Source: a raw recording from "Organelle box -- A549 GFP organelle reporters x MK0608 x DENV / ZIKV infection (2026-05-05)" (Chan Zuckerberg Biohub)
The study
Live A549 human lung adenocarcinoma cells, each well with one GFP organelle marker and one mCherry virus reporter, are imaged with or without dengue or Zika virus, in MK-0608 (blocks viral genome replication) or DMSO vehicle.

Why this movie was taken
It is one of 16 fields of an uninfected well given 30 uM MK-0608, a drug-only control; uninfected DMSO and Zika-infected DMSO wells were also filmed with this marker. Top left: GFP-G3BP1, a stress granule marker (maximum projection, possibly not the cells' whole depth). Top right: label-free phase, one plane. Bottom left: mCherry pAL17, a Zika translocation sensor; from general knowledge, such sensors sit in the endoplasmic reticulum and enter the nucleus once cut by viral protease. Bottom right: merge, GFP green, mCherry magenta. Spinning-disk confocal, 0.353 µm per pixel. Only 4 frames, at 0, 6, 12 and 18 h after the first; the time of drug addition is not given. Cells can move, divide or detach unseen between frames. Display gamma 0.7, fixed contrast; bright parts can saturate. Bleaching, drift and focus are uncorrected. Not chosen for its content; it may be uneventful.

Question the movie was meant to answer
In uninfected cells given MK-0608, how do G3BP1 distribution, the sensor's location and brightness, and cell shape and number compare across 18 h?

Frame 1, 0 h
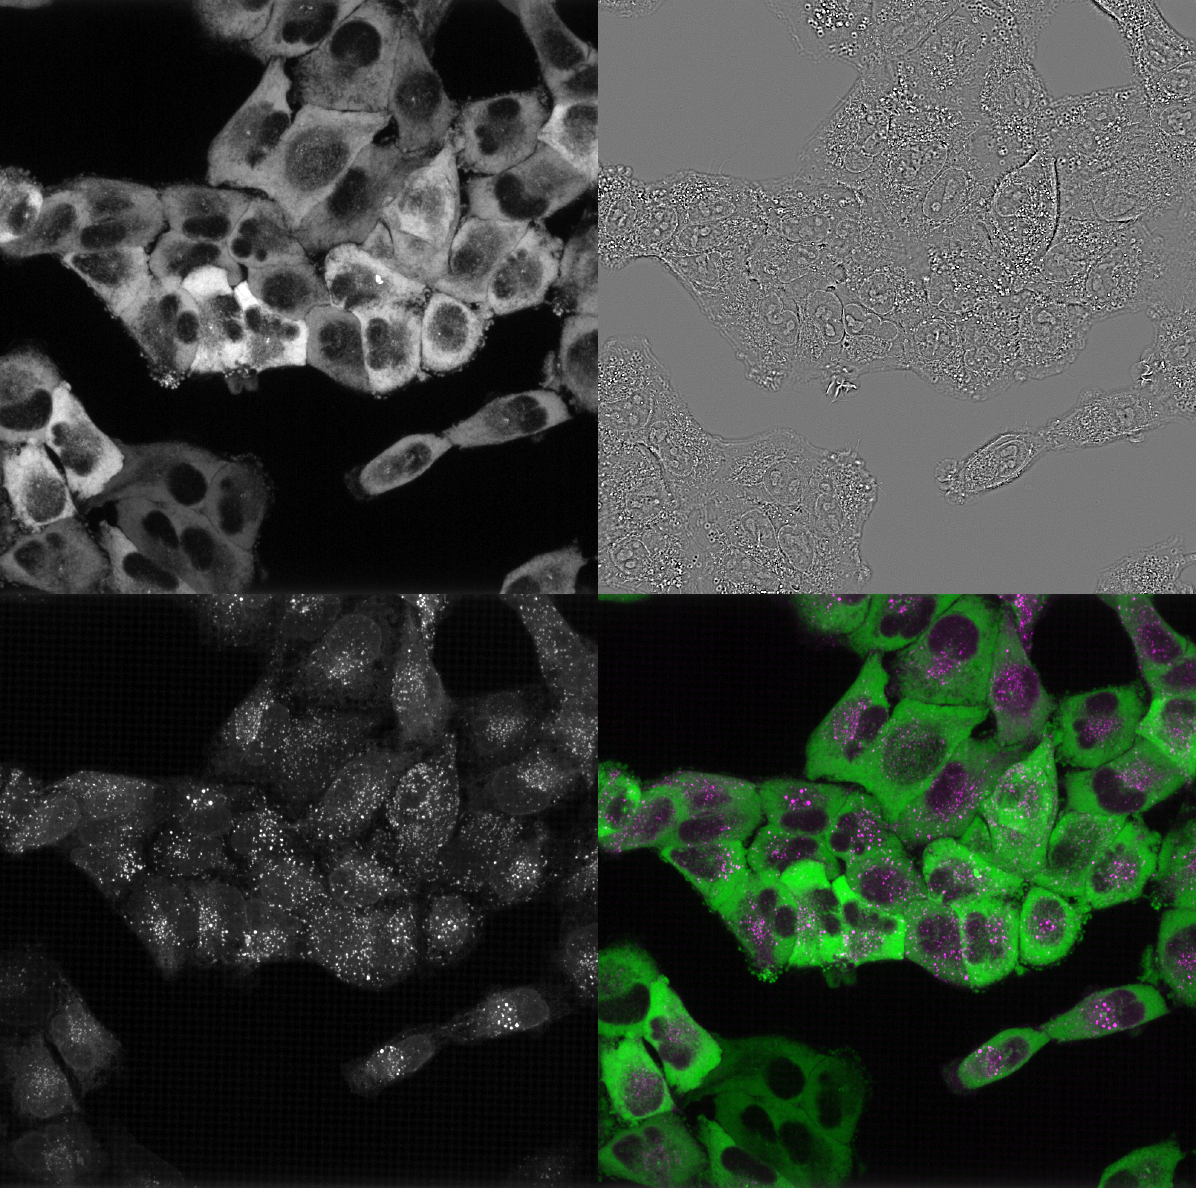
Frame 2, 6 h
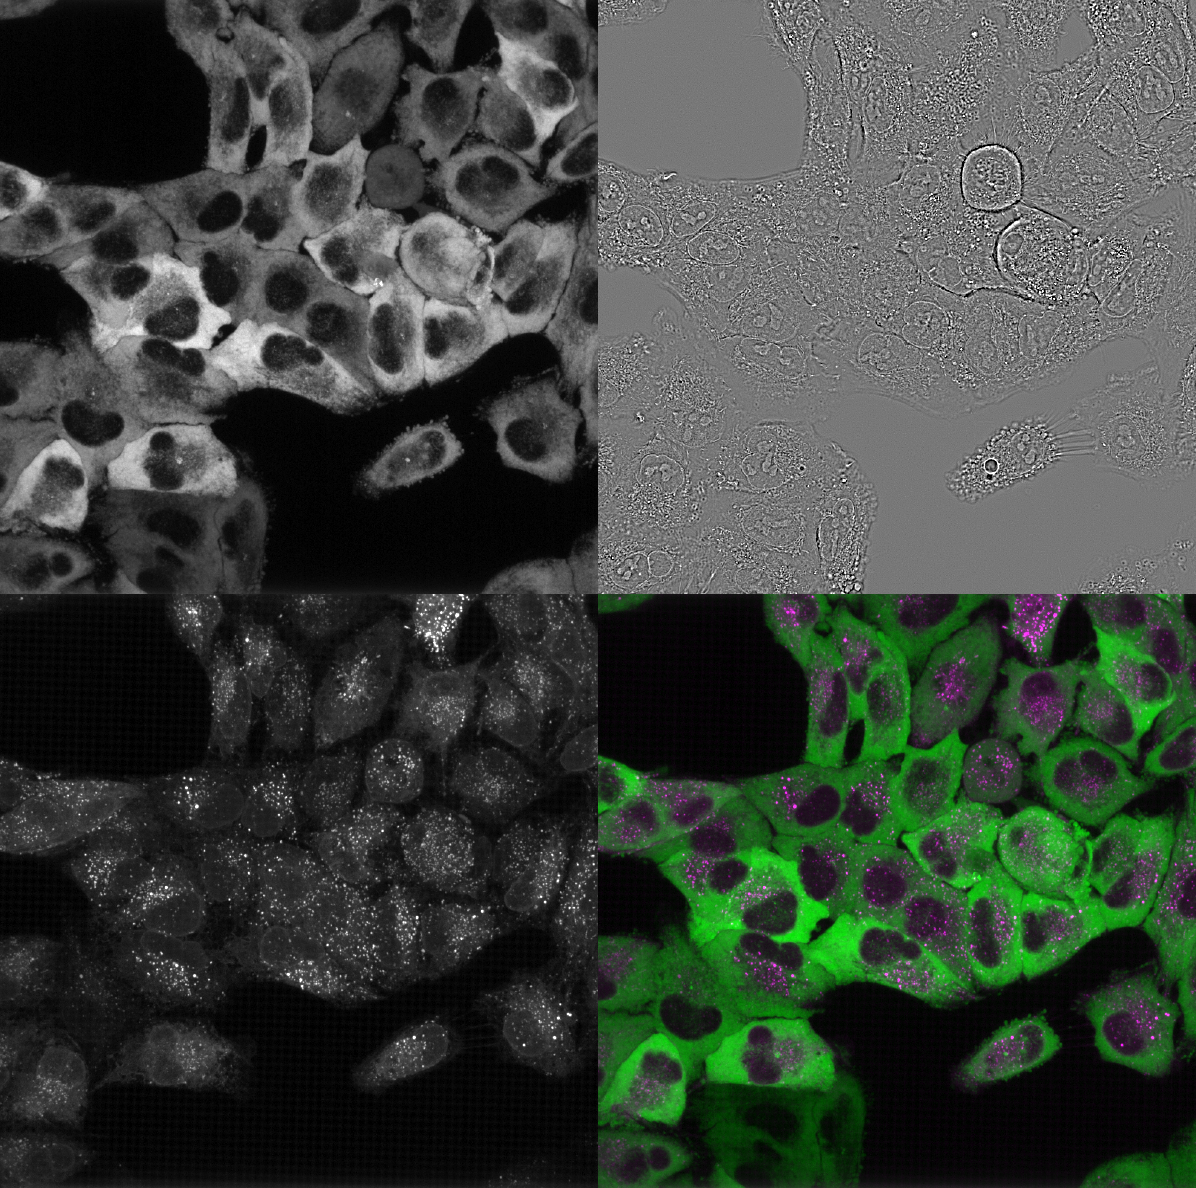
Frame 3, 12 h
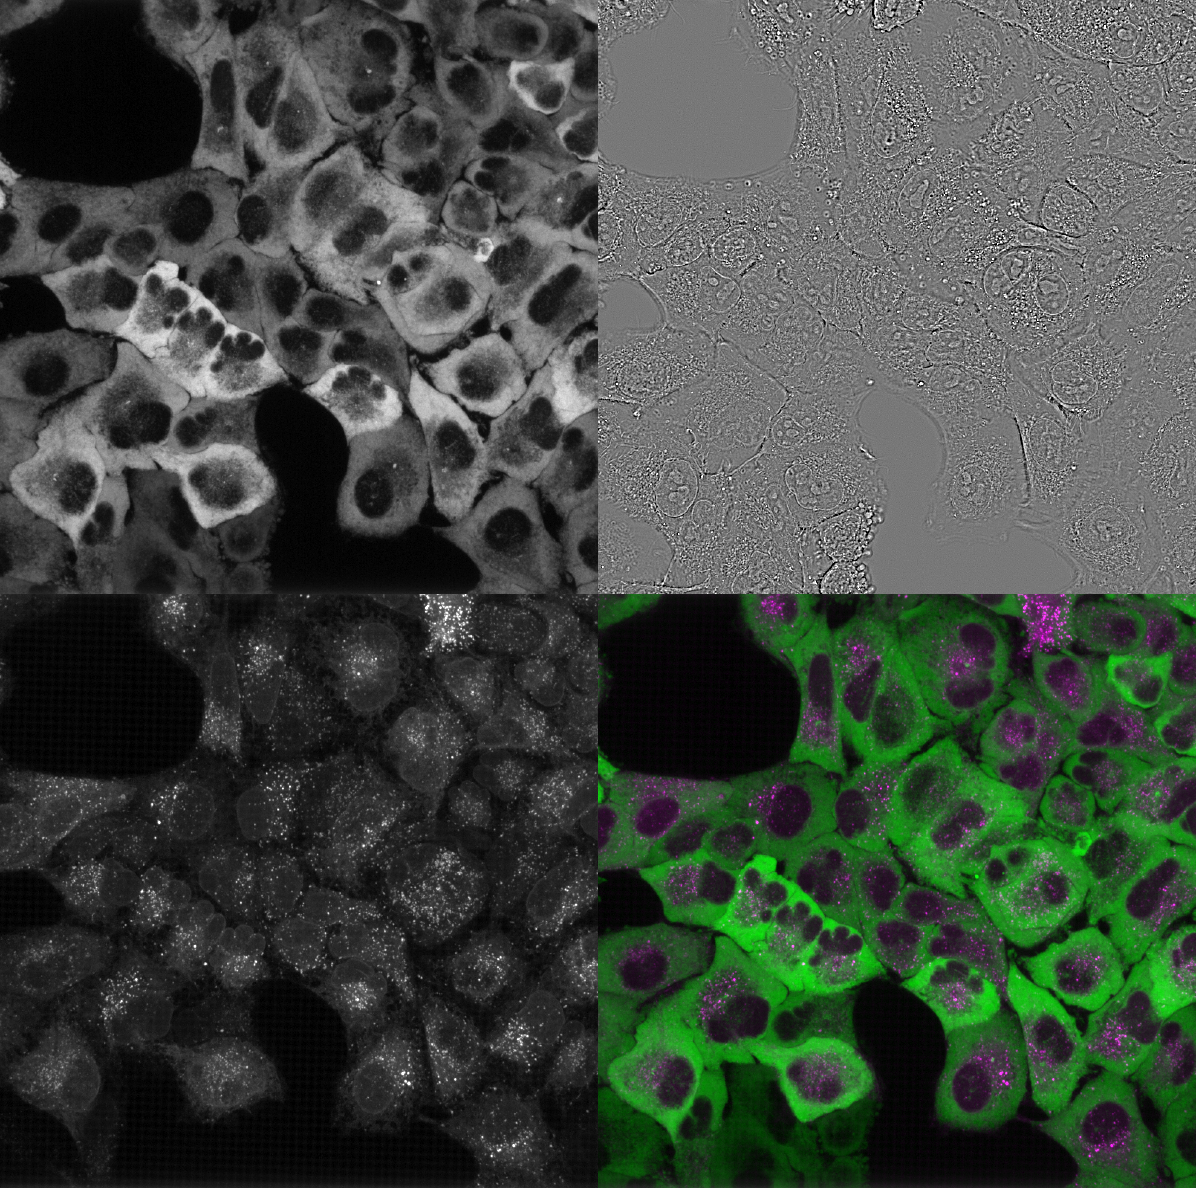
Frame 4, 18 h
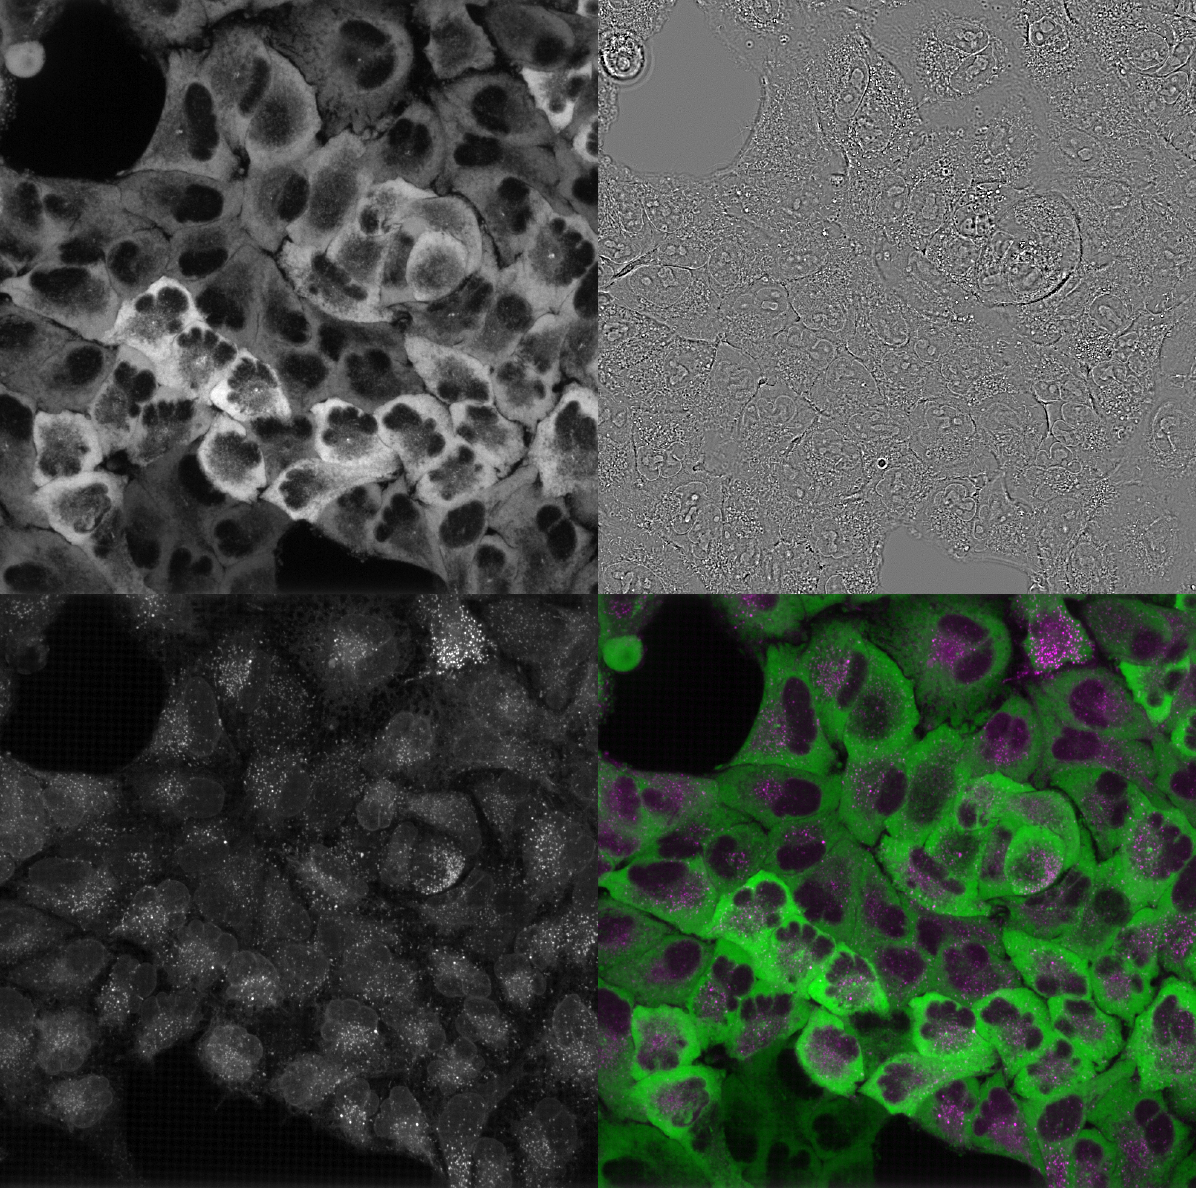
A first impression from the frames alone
Flower-like nuclear lobing becomes common as the sheet crowds, and may be changeable rather than fixed. Frames: the brightest cells have several rounded nuclear lobes at 0 h. The nuclei of the bright cells in that place look smoother and larger at 6 h, when those cells are spread. At 12 h three bright cells in a row have strongly scalloped nuclei, and by 18 h many cells do. Knowledge: lobing can follow uneven nuclear reassembly after mitosis, or folding of the nucleus by cytoskeletal force or low tension. Inference: the dip at 6 h and the rise with crowding fit folding that depends on cell spreading better than a permanent mitotic defect, but cell identity across 6 h gaps is unsure. Lobing also occurs in uninfected DMSO wells, so the drug is not needed.

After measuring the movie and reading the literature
Petal-shaped nuclei: division confounds the folding claim
Lung cancer cell nuclei with several rounded petals are real and also occur without drug or virus, but the change from smooth to petal-shaped that suggested one nucleus folding up probably spans two cell divisions, and neither crowding nor division was shown to be the general cause.

Some A549 nuclei here look like flowers. The shape is real: it shows in the G3BP1 shadow, in the mCherry rim, and in phase for several nuclei. Maximum projection can exaggerate gaps between lobes, or hide lobes under bright cytoplasm, so counts depend on cell thickness; it cannot make the mCherry rim scalloped in register. Patches were cropped and contrast-normalised, which also makes lobes easier to see in bright cells. No averaging was used.

In shuffled patches 72 of 300 nuclei were lobed. In the main movie the fraction rose from 4/31 to 20/50, so the late rise is there; a field-wide dip at 6 h is not, and none of the 4 other scored movies shows a steady rise. Lobing occurs in DMSO, so the drug is not required.

The argument for reversible folding rests on one bright group. It has 2 cells at 0 and 6 h and 4 small, lobed cells at 12 h, with summed area (1827 and 1903 µm2) and GFP (5690 and 5706) almost unchanged between 6 and 12 h. Two divisions are the likely reading, so this is not evidence that one nucleus refolded. Outlines were drawn by hand and identity is inferred. From 0 to 6 h the two cells enlarged and became less lobed without a change in number, which does favour changeable shape.

I first took division to be the general source of lobes. The test does not support that. At the place of 11 mitotic or just-divided cells, 6 h later, a clearly lobed nucleus was present in 3, possibly 4; random pairs would give about 42%. Lobed nuclei have no smaller shadows, and lobed fraction does not follow growth in number. Crowding does no better: within frames density and cover do not predict lobing, nor does field cover. Only G3BP1 brightness does (p=0.001), and thickness or visibility may explain it. Examples in G2_11 and G3_0 fit division but were chosen by eye.

So the shape is seen and the cause is untested. Lobulated nuclei and vimentin-dependent dysmorphia in A549 are in print (PMC11647624), as are reversible density-linked wrinkles in MCF10A (PMC13650492). Progerin lobulates nuclei after mitosis (PMC13327547) and excess TPX2 makes post-mitotic ring nuclei (PMC7072206). What remains is a caution: with 6 h frames, a nucleus that seems to refold may be its daughters. Frames every 5-10 min with a lamin or DNA marker would decide.

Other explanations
1. Folding set by spreading or crowding, about 25% as main cause. For: main movie crowds as lobing rises; pooled cover is slightly higher for lobed (median 1.0 against 0.98, p=0.005); density is borderline when pooled (p=0.053); from 0 to 6 h the 2 bright cells spread and became less lobed with no change in number, so change in interphase is plausible. Against: within frames density (p=0.47) and cover (p=0.16) do not predict lobing; lobed fraction did not follow field cover (rho 0.25, p=0.36, n=15); cell spread area itself was not measured in bulk.
2. Vimentin or other perinuclear filaments, about 30% as main cause, untested. Lobes often face the organelle-rich pole (by eye, not counted).
3. G3BP1 level: the only link that survives within frames (0.225 against 0.161, p=0.001). It could be cell thickness or easier visibility; as a cause about 5%.
4. Lineage: inherited tendency, since bright lobed cells cluster. About 15%, untested.
5. MK-0608: not required (10 lobed nuclei of 37 in G2_6, and 7 of 37 in G2_11 taken as 15 of 74 over both DMSO movies; see a check pooled counts 5/17, 4/20, 2/15, 4/22). An effect on amount cannot be tested with one well each.

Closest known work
Nearest: PMC11647624 (opened, passages): crumpled and lobulated nuclei in MDA-MB-231, with vimentin at the concavity; vimentin needed for TGF-beta-induced dysmorphia in A549. Same cell line and lobulated class. Left as new: only live images at 6 h steps in untreated or drug-only reporter cells.
PMC13650492 (opened, passages): wrinkles in MCF10A rise with density, follow rounding and reverse on spreading. Same idea as the first reader's; wrinkles, not petals, and not A549.
PMC13327547 (opened, passages): progerin makes U2OS nuclei strongly lobulated after mitosis; needs progerin.
PMC7072206 (opened, passages): excess TPX2 gives post-mitotic doughnut nuclei, often with the centrosome inside; overexpression in RPE-1, rings not petals.
PMC10308086 (opened, passages): excess lamina area predicts wrinkles that smooth on spreading.

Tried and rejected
Mitotic origin as a general rule: 3 of 11 events clearly lobed, no enrichment. Smaller nuclear shadows in lobed cells: no. Lobing following growth in number or field cover: no. Local density or cover within frames: no, with imperfect candidates in the density measure, so a weak link could be missed. Rise with time elsewhere: no. Automatic solidity: segmentation unreliable. Threshold outline of the bright group: fragmented, replaced by hand outlines. Searches gave no report of post-mitotic petals in unperturbed A549, but were limited to open papers.

